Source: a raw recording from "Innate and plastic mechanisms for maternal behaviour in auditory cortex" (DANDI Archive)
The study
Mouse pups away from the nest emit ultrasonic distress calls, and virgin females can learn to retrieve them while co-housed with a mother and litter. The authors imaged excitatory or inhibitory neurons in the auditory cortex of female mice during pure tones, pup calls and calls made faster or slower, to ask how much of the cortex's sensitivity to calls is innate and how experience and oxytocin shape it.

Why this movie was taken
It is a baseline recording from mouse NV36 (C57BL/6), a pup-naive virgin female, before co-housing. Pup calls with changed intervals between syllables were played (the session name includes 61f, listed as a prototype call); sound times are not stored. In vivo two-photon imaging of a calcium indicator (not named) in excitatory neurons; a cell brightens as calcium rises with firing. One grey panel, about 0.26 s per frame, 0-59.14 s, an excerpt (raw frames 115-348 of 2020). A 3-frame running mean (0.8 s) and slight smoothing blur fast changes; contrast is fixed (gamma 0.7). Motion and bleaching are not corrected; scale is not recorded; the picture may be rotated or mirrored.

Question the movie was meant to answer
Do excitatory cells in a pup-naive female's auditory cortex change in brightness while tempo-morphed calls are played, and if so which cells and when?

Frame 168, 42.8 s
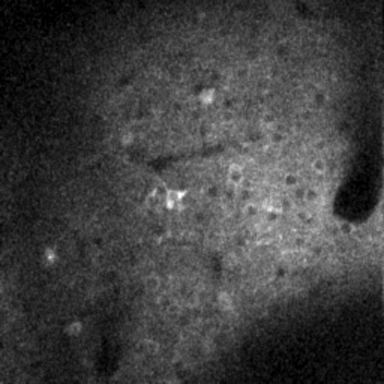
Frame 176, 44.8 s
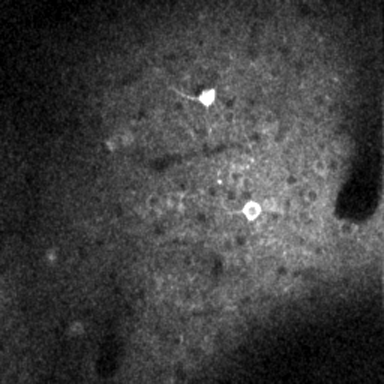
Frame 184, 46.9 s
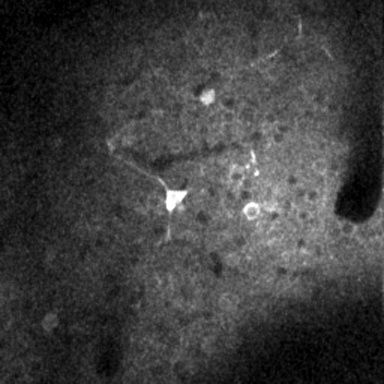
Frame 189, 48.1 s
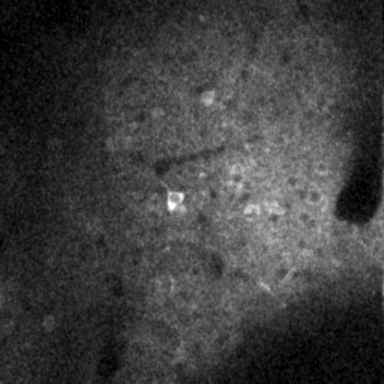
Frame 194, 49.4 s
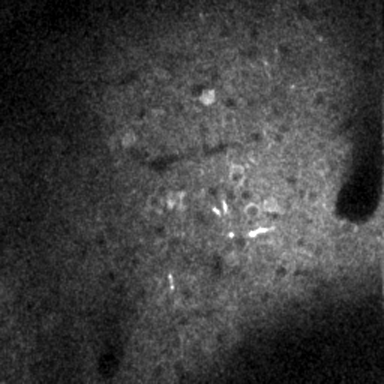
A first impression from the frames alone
A small profile at the far end of the triangular neuron's dendrite lights before three of that neuron's four bursts. Frames: at 46.9 s the long dendrite of the triangular neuron ends at, or passes through, the spot where the small profile lights. The profile is bright at 42.0, 44.8-45.6 and 52.0-52.2 s. The soma bursts at 42.8, 46.1-46.6 and 53.8-54.0 s, so the profile leads by about 1-2 s. At 52.2 s the profile is bright while the soma is lost among patches; at 54.0 s the reverse holds. The weak rise at 50.2 s has no noted lead. The profile lights again at 58.9-59.1 s, just as the excerpt ends. Inference: this could be a distal dendritic calcium event preceding somatic firing, a second cell that drives or shares input with the triangular neuron, or chance. The notes treated the profile as an unrelated repeatedly active cell. Onset at 42 s is weakened by a focus change.

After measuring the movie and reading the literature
Flashes at dendrite's end look like another cell
A small spot brightened about 1.5 seconds before three of a neuron's four bursts, but its signal separates from that neuron's, so it is probably a neighbouring cell, and so few events, one confounded by a focus change, cannot show that the two are linked.

A triangular neuron in the auditory cortex of a pup-naive female fires four times in the last 20 s of this excerpt. The first reader saw a small profile at the far end of its dendrite light up before three of the bursts. If the profile were that dendrite's tip, this might be a dendritic event before firing.

Three tests could not be run: a depth stack, the remaining raw frames and alignment to sound. What follows is limited by that.

The order is there in 3 of 4 bursts, with leads of about 1.4-1.9 s. One of these three pairs is unsafe: the image refocuses between frames 165 and 166, just as the soma jumps and the profile collapses. Two pairs lie in stable focus. A profile bump at 31.7 s has no burst after it, and the last event is cut off.

The profile does not behave as part of the triangular neuron. Its middle and proximal shaft stays within its quiet range in all 4 profile events and exceeds it in all 4 bursts, strongly in one and weakly in three. In a regression over stable-focus frames, the neuron's trace explains nothing within the profile (mean t -0.3 to 0.5), while its dendrite is traced to the profile's lower edge. Against this, the most distal shaft rises in 1 of 4 profile events (z 2.5), some burst signal lies at the profile's edge, and the profile has a small bump as the main burst decays. I infer a separate small or partly in-plane cell; its identity is not shown. Published imaging of reconstructed cells in another area found that nearly all tuft events also appear in the soma.

Whether this second cell is linked to the first is untested. The correlation of rises (0.55 at 1.54 s) exceeds all circular shifts, and it alone of 156 sources leads three bursts. But the pair was chosen by eye. Onset counts give p = 0.03 over the clip, 0.11 in the active window and 0.27 without the unsafe pair. Among 38,488 ordered pairs, 126 meet the same rule, against 79-96 in shuffles. In the one comparable movie of this mouse, the neuron's single small event had no profile event before it.

Viewing one plane can make separate structures look joined, and a 59 s excerpt makes chance order likely. The 0.8 s average cannot create a 1.5 s lag. The source paper could not be read. This is most likely two cells with coincidental order, and nothing new is left.

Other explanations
1. Functionally linked second cell, or shared sound-driven input (about 13%). FOR: similar lag in 3 of 4 bursts, cross-correlation above shifts, both cells active only after 40 s. AGAINST: 1 of 3 pairs confounded, p = 0.27 without it, no repeat in 1 testable movie, and 1.5 s is too long for a single synapse (established knowledge). Shared sound drive is untestable without sound times; the onset scan peaked at a 3.2 s period (power 8.1) and was not tested for significance across periods.
2. Distal dendritic calcium event of the triangular neuron (about 5%). FOR: contact in projection, distal shaft z 2.5 in event 2, faint edge signal. AGAINST: silent middle and proximal shaft in 4 of 4 events, regression separation. A lag of 1.5 s is too long for conduction along a dendrite, although a delayed effect is conceivable.
3. Focal-depth change alone (about 2%). FOR: pair 1 and the 31.7 s bump coincide with focus shifts. AGAINST: events 2 and 3 peak while the focus index is flat.

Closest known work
Nearest opened: PMC6974354. Soma, trunk and tuft calcium imaged in reconstructed layer 5 cells of mouse visual cortex; almost all tuft events were also seen in the soma, branch-specific events rare. Same question of dendrite versus soma; differs in area, layer and reconstruction. It argues against a private dendritic event but does not test this cell.
PMC7318612 (opened): axial shifts of a few microns change brightness of small structures. Same confound as pair 1; differs in imaging synaptic boutons, and it notes that cell bodies are less affected.
PMC6664352 (opened at passages): review of calcium signals in cell bodies, axons and dendrites; background.
PMC8376248 (search text only): stability of co-active ensembles in visual cortex; background.
Nothing is left as new: two nearby structures active at separate times is ordinary.

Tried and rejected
Profile as dendrite tip: not supported by shaft traces (0 of 4 profile events) and regression. Focus alone: rejected for events 2 and 3. Common stimulus rhythm: weak 3.2 s peak, inconclusive. Repeat in matched-plane movie: none, weak test. My earlier wording that the dendrite clearly bypasses the profile was too strong: it is traced to the lower edge and is uncertain beyond. Sensitivity: the shaft trace finds the main burst strongly (16.8) but the other three only at 2.1-3.7, so a weak shaft signal in profile events could be missed.
Processing: the 3-frame mean blurs onsets by about one frame either side, too little to create a 1.5 s lag; projection of one plane can make two structures seem joined; the 59 s excerpt limits counts to four bursts and cuts off the last profile event; no motion correction allows the pair 1 confound; 8-bit display saturates the brightest cells, so peak heights are lower bounds there.

